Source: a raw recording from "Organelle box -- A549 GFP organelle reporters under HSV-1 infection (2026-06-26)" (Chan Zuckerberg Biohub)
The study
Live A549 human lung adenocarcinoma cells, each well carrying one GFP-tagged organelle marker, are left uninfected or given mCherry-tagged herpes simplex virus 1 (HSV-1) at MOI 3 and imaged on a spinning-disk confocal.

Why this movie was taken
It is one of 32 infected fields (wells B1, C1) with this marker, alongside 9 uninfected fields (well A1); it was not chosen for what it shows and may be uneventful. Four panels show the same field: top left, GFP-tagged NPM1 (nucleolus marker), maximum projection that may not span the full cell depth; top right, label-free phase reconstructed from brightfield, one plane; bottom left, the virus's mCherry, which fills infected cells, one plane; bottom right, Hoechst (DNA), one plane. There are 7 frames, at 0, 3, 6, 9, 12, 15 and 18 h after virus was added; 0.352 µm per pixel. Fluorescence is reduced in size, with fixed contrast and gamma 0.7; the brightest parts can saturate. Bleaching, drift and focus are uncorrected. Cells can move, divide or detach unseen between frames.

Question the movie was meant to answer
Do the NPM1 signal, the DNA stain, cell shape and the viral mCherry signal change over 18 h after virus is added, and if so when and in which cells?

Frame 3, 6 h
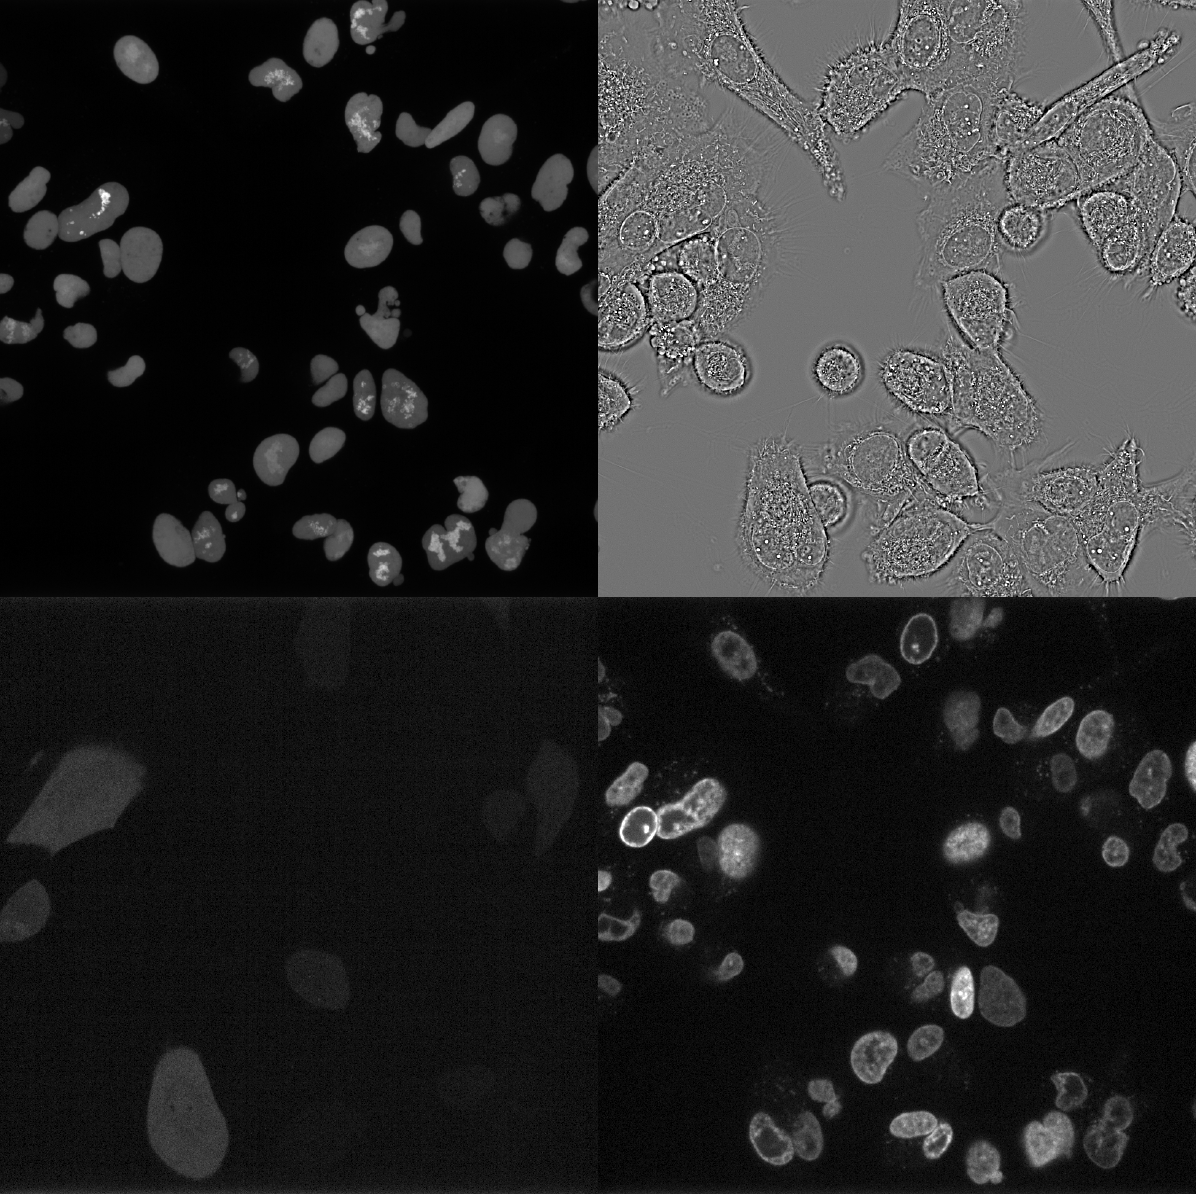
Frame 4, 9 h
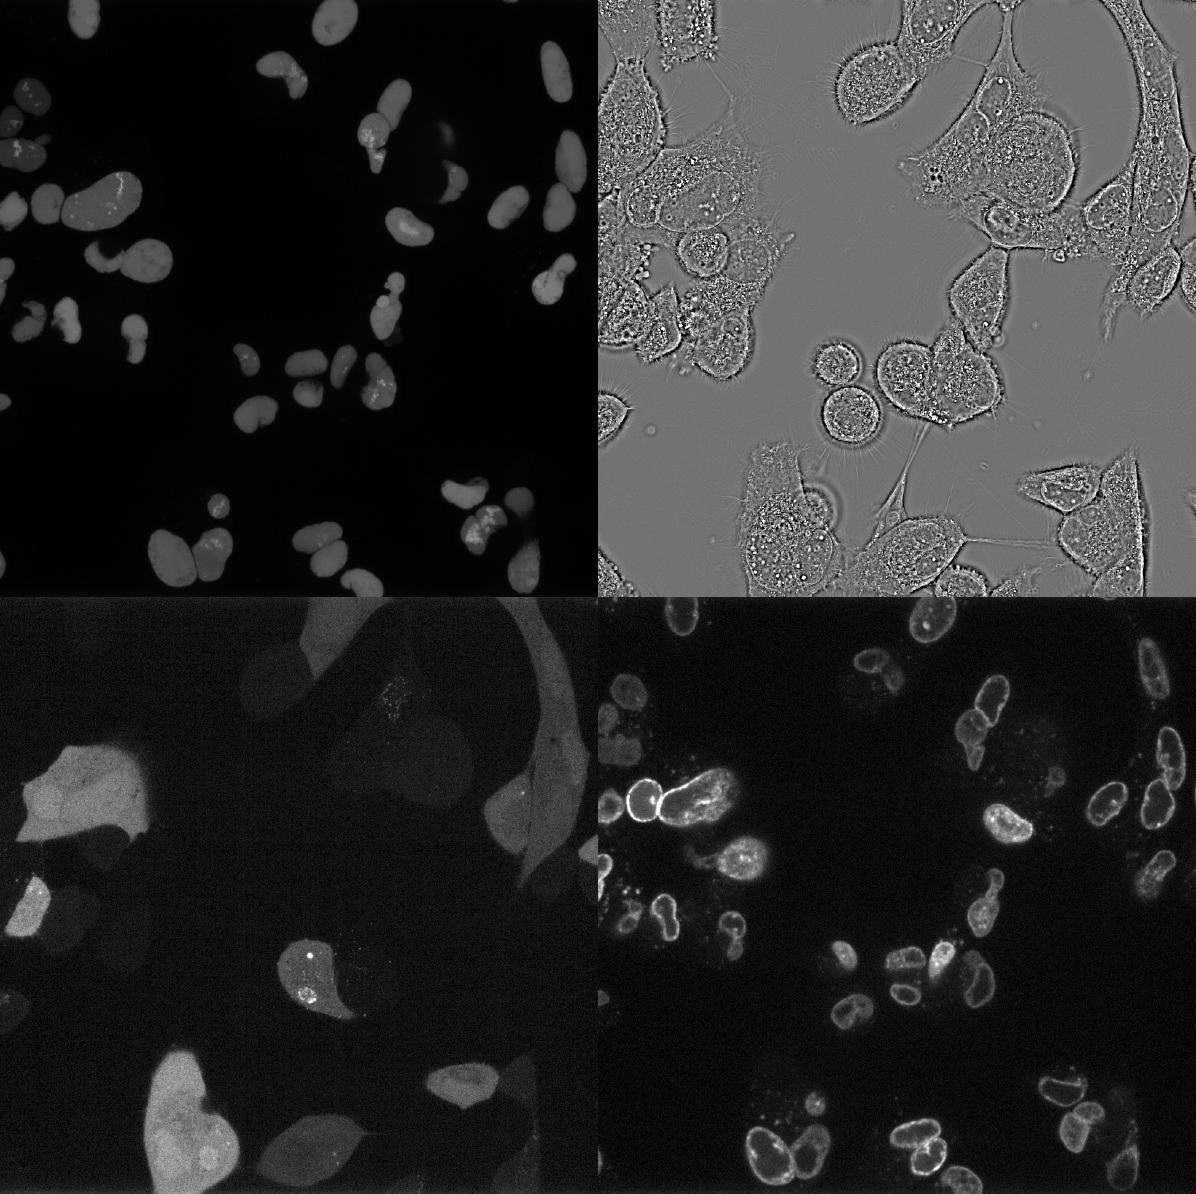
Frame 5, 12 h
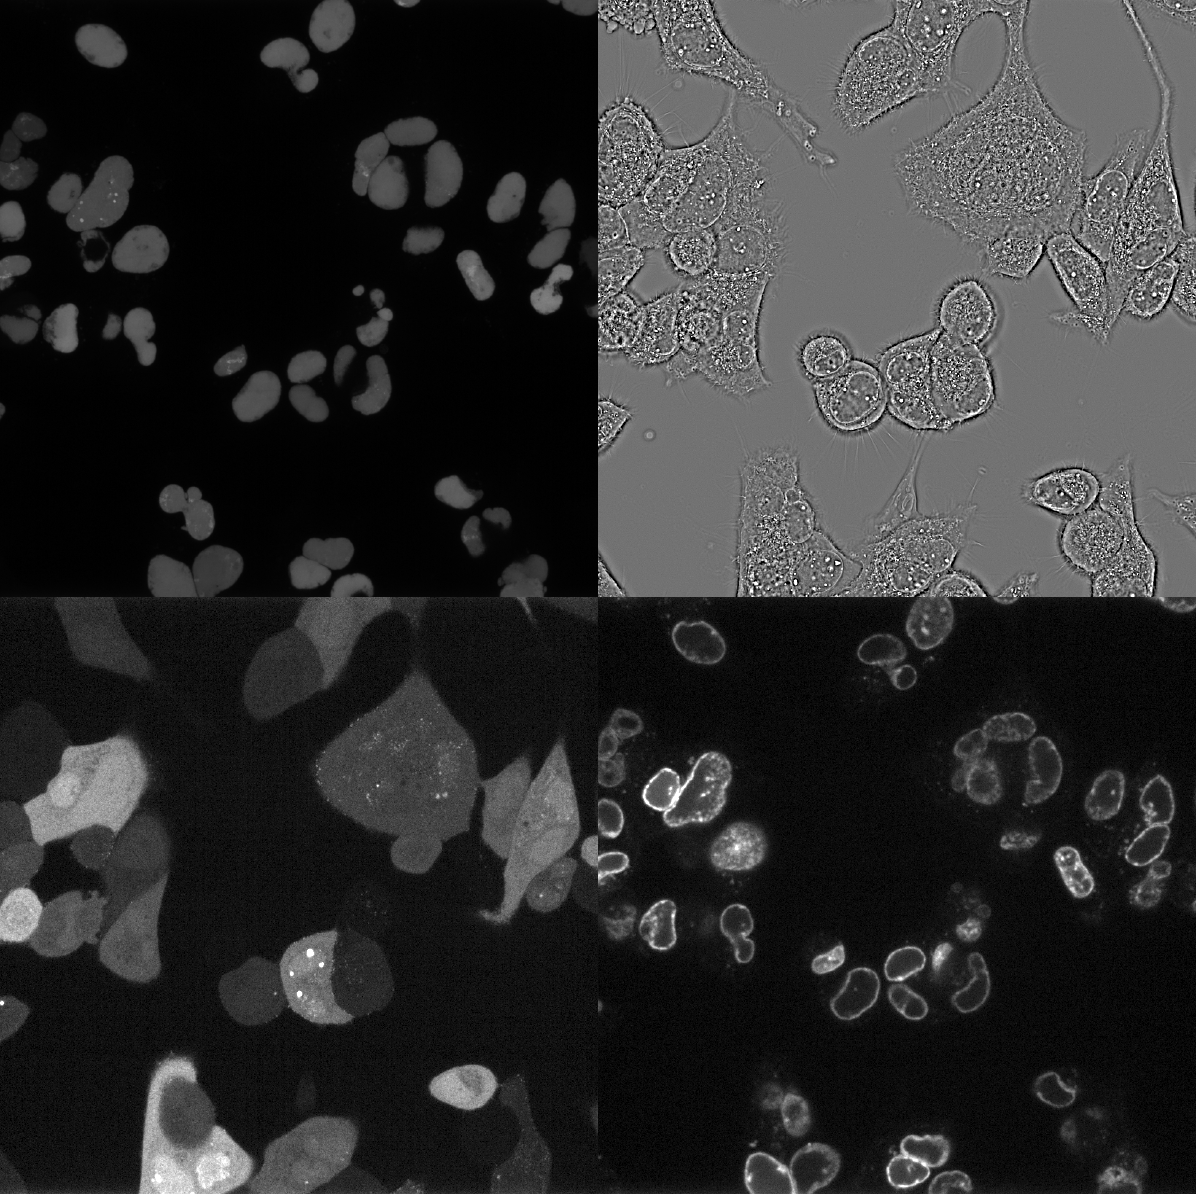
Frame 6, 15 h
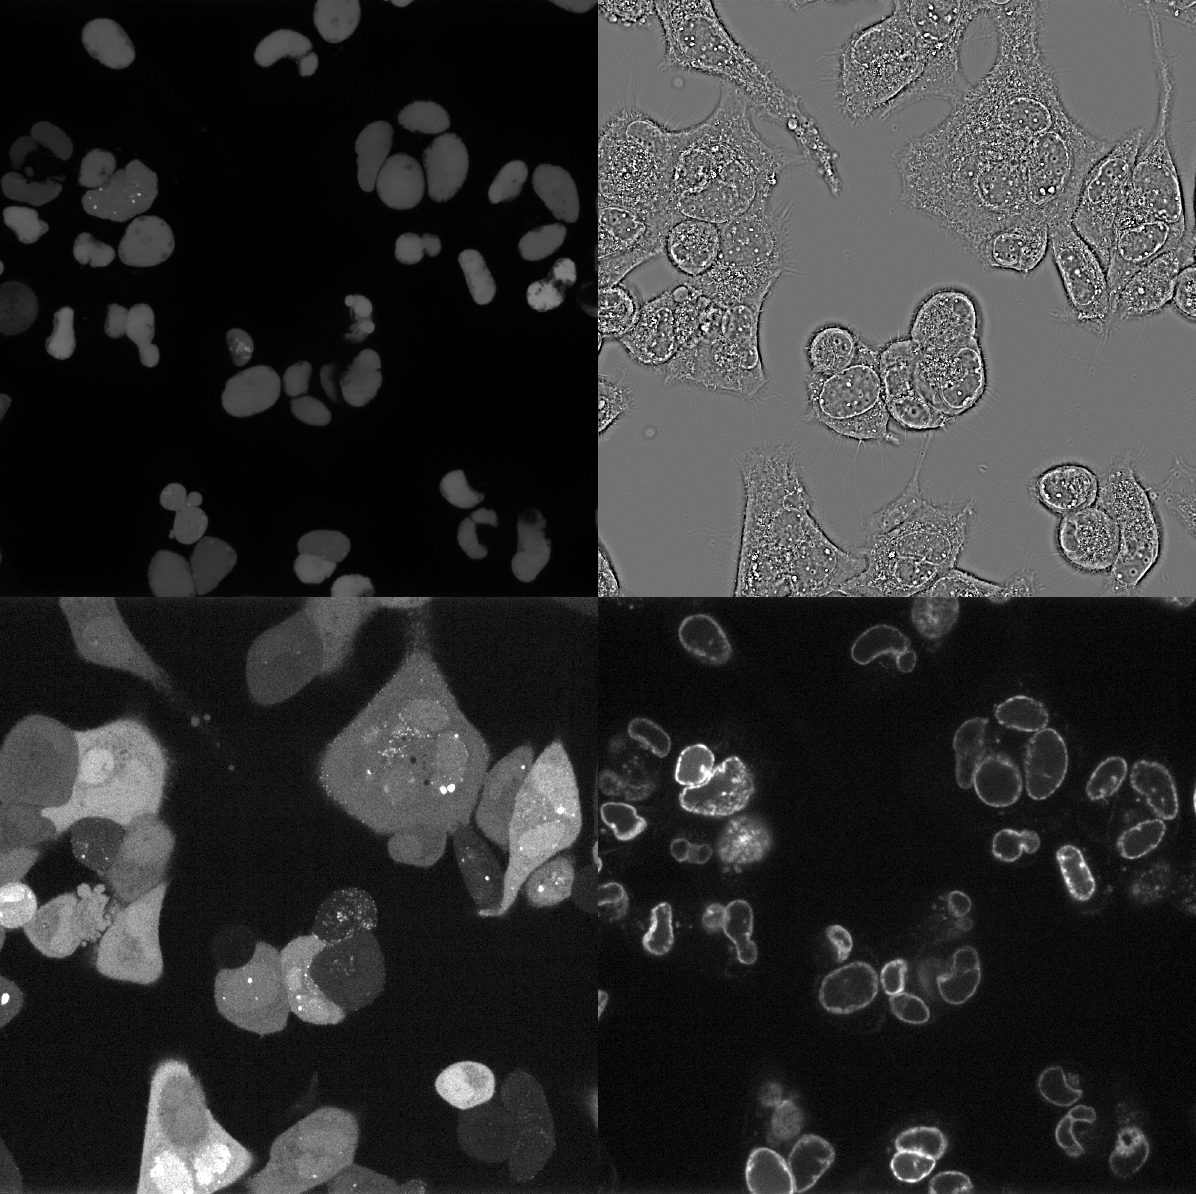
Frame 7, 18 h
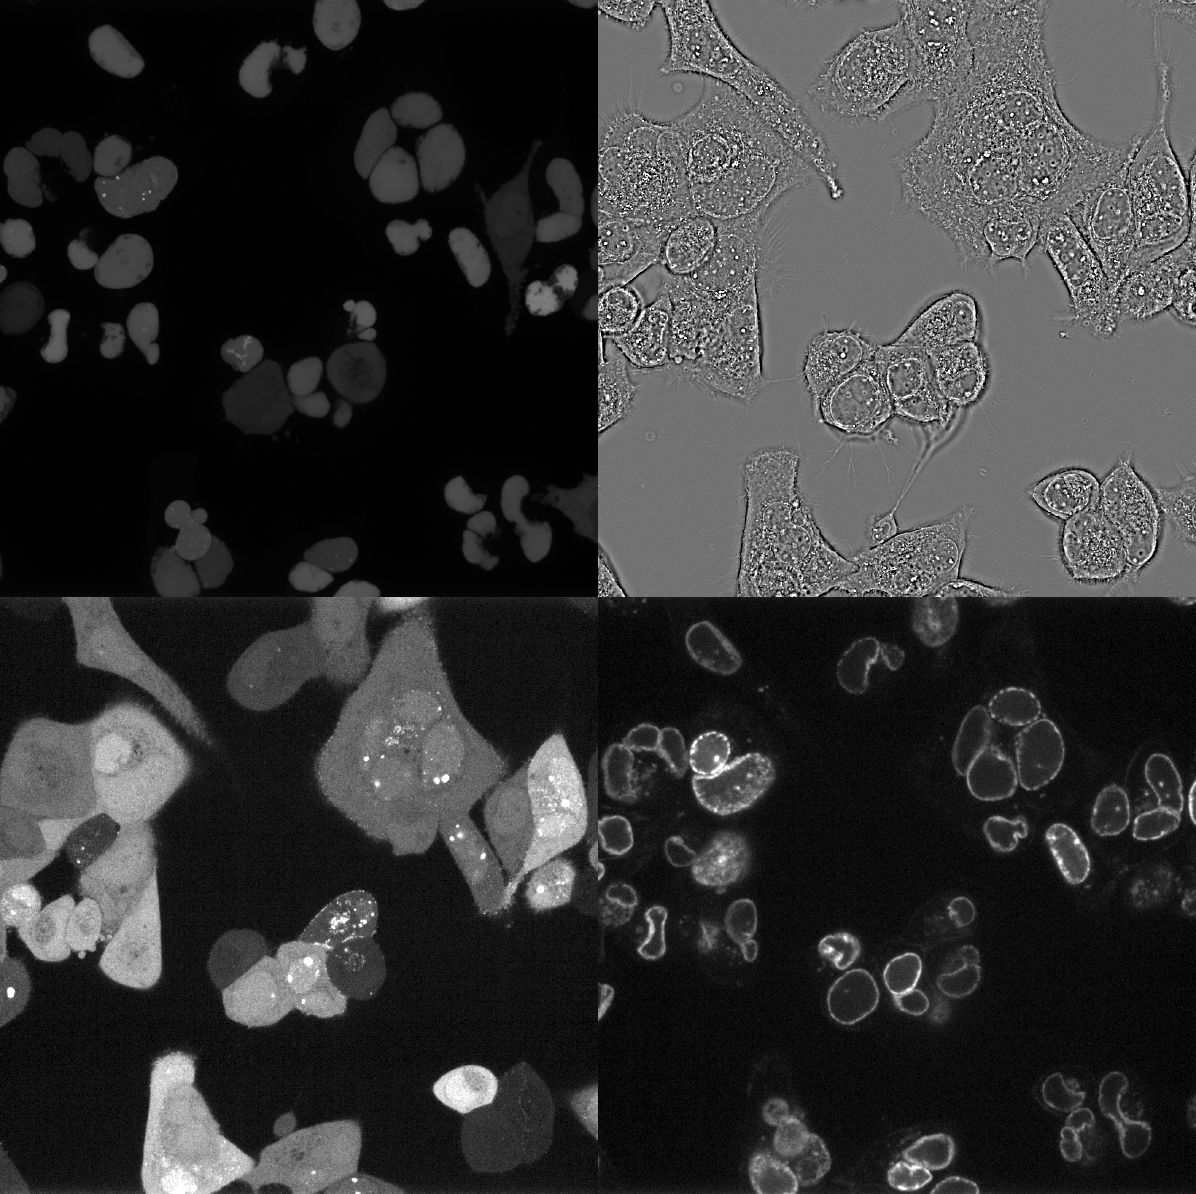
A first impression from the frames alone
Cytoplasmic mCherry puncta appear while the cells' diffuse mCherry is still very weak. Seen: at 9 h a compact patch of fine puncta lies in the upper group while its diffuse mCherry is barely above background, and fainter puncta lie beside the bright central cell. By 15-18 h the central cluster's upper cell has many bright puncta but little diffuse signal, while adjacent cells show the reverse. Known: mCherry resists acid and proteolysis and can persist in endolysosomes. Inference: the puncta may be material taken up from input virus or from neighbours, autophagic turnover, or a Golgi-like assembly site, rather than a simple consequence of high expression.

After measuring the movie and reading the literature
Some early viral red dots overlie nuclei
In herpesvirus-infected lung cells, red dots from the virus's tag can show up while the rest of the cell is still faint; the clearest early cluster in this movie overlies a nucleus already altered by infection, while the central group's dots lie mostly outside nuclei, and what either kind of dot is made of was not tested.

What could not be tested comes first: the dots' composition, their depth and whether they precede diffuse signal. The tagged gene is unnamed, mCherry is one plane, frames are 3 h apart and there are no organelle markers. The test for nuclear location also came out mixed: with both nuclear masks, 3 of 8 chosen regions showed more nuclear dots than chance.

The first reader's dots are real. At 9 h the upper group has 22 on diffuse signal of 34-42 against 20 outside, so diffuse signal is already present when dots are first seen. Similar dots occur in all 3 other infected movies opened; 2 uninfected movies had none in 14 field-frames.

The upper patch is the main correction. 16 of 22 dots overlie one nucleus by NPM1 and 17 by single-plane Hoechst, against about 5 when the cluster is moved at random (p=0.02). That nucleus has peripheral DNA and dispersed NPM1. The clearest repeat is C1_2 at 6 h, 50 of 52 dots (p=0.001). Because GFP is a projection and optical sections are thick, dots just above or below a nucleus could mimic this; agreement with Hoechst lowers that risk but does not remove it. The dots themselves are not from averaging or display, since uninfected and early fields lack them.

In four fields, faint nuclei with peripheral DNA carried dot clusters in 16 of 65 records, others in 2 of 105, in the same direction in each movie. These come from only 11 sites, 4 of them in C1_2, so the pooled p-value is too strong. Exceptions include a punctate nucleus with intact nucleoli and no peripheral DNA, and 49 of 65 peripheral-DNA nuclei have no cluster.

The central group is different and fits the first reader's word 'cytoplasmic': 1 of 12 dots in the NPM1 mask at 9 h. Thirteen records with dots only around the nucleus lacked peripheral DNA, so bystander or early cells are not excluded there. Dots were not nearer bright cells than random pixels, which gives transfer no support, and near-absence at 0-3 h argues against input virus.

The best inference is new viral product at nuclear sites in some cells and cytoplasmic sites in others, about 65%. Comparable nuclear and cytoplasmic patterns at 4-12 h are published for capsid-tagged HSV-1, and juxtanuclear onset for tagged gC. What is left as new is descriptive. Dots in this dataset need a nuclear mask, an mCherry stack and the tag's identity before being read as uptake.

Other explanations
1) Input virus fluorescence taken up: about 7%. Essentially no dots at 0-3 h; single dim particles could be missed.
2) Transfer from bright neighbours or surface progeny: about 10% for nuclear-overlying clusters, about 35% for cytoplasmic/edge dots. For: some outline cell edges beside bright cells, and the 13 records with only surrounding dots lack peripheral Hoechst, as bystanders might. Against: no attraction to bright cells in 12 field-frames; the two with p<0.05 were farther.
3) Autophagy or lysosomes: about 10% for nuclear-overlying clusters, about 20% for cytoplasmic; needs LysoTracker, LAMP1 or LC3, which cannot be run here.
4) Golgi-like assembly: about 35% for cytoplasmic clusters; needs a Golgi marker.
5) Perinuclear dots above or below the nucleus: about 25% for the nuclear class; needs an mCherry stack.
6) Autofluorescence, bleed-through, display: under 3%.
7) Phase-bright nuclear spheres: phase at dots near the nuclear median in 5 of 6 regions; the sixth, C1_2 at 15 h, was brighter (136 vs 112, only 4 dots).

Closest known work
Nearest: PMC3432071 (opened). Fluorescent-VP26 HSV-1 with single, grainy or aggregated nuclear capsid signal at 4-12 h and cytoplasmic capsid dots. Same: timing, granular nuclei, nuclear blobs, cytoplasmic dots. Differs: known capsid tag, Vero cells, fixed. Left as new: only the dot-versus-diffuse description in this unnamed-tag A549 dataset.
PMC4664988 (opened): VP26 fusions in PRV including mCherry; nuclear capsids and aggregates at 6 h. Different virus.
PMC7948757 (opened in part): HSV-1 gC-mCherry appears late, first beside the nucleus; fits cytoplasmic clusters, not nuclear dots.
PMC12716837 (opened in part): VP26 nuclear capsids; VP26/gM-mCherry particles at juxtanuclear sites and between cells.
PMC3931630 (abstract only): released mCherry in lysosome work.

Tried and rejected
A check gave no output, probably the time limit; rerun as a check. The looser detector counted noise in bright cells and was replaced. Proximity to bright cells: no attraction. Pooled nuclear excess: modest. Phase spheres: no general match. All 18 punctate records had more dots per area inside than around, but they were selected for nuclear dots, so this is not counted as evidence; the nucleus/ring brightness comparison in a check shares that bias. Records included split and repeated nuclei, so sites were recounted as 11. My earlier wording that punctate cells are well into infection was too wide and is withdrawn. Not runnable: order within 3 h, depth of mCherry, organelle or capsid identity.

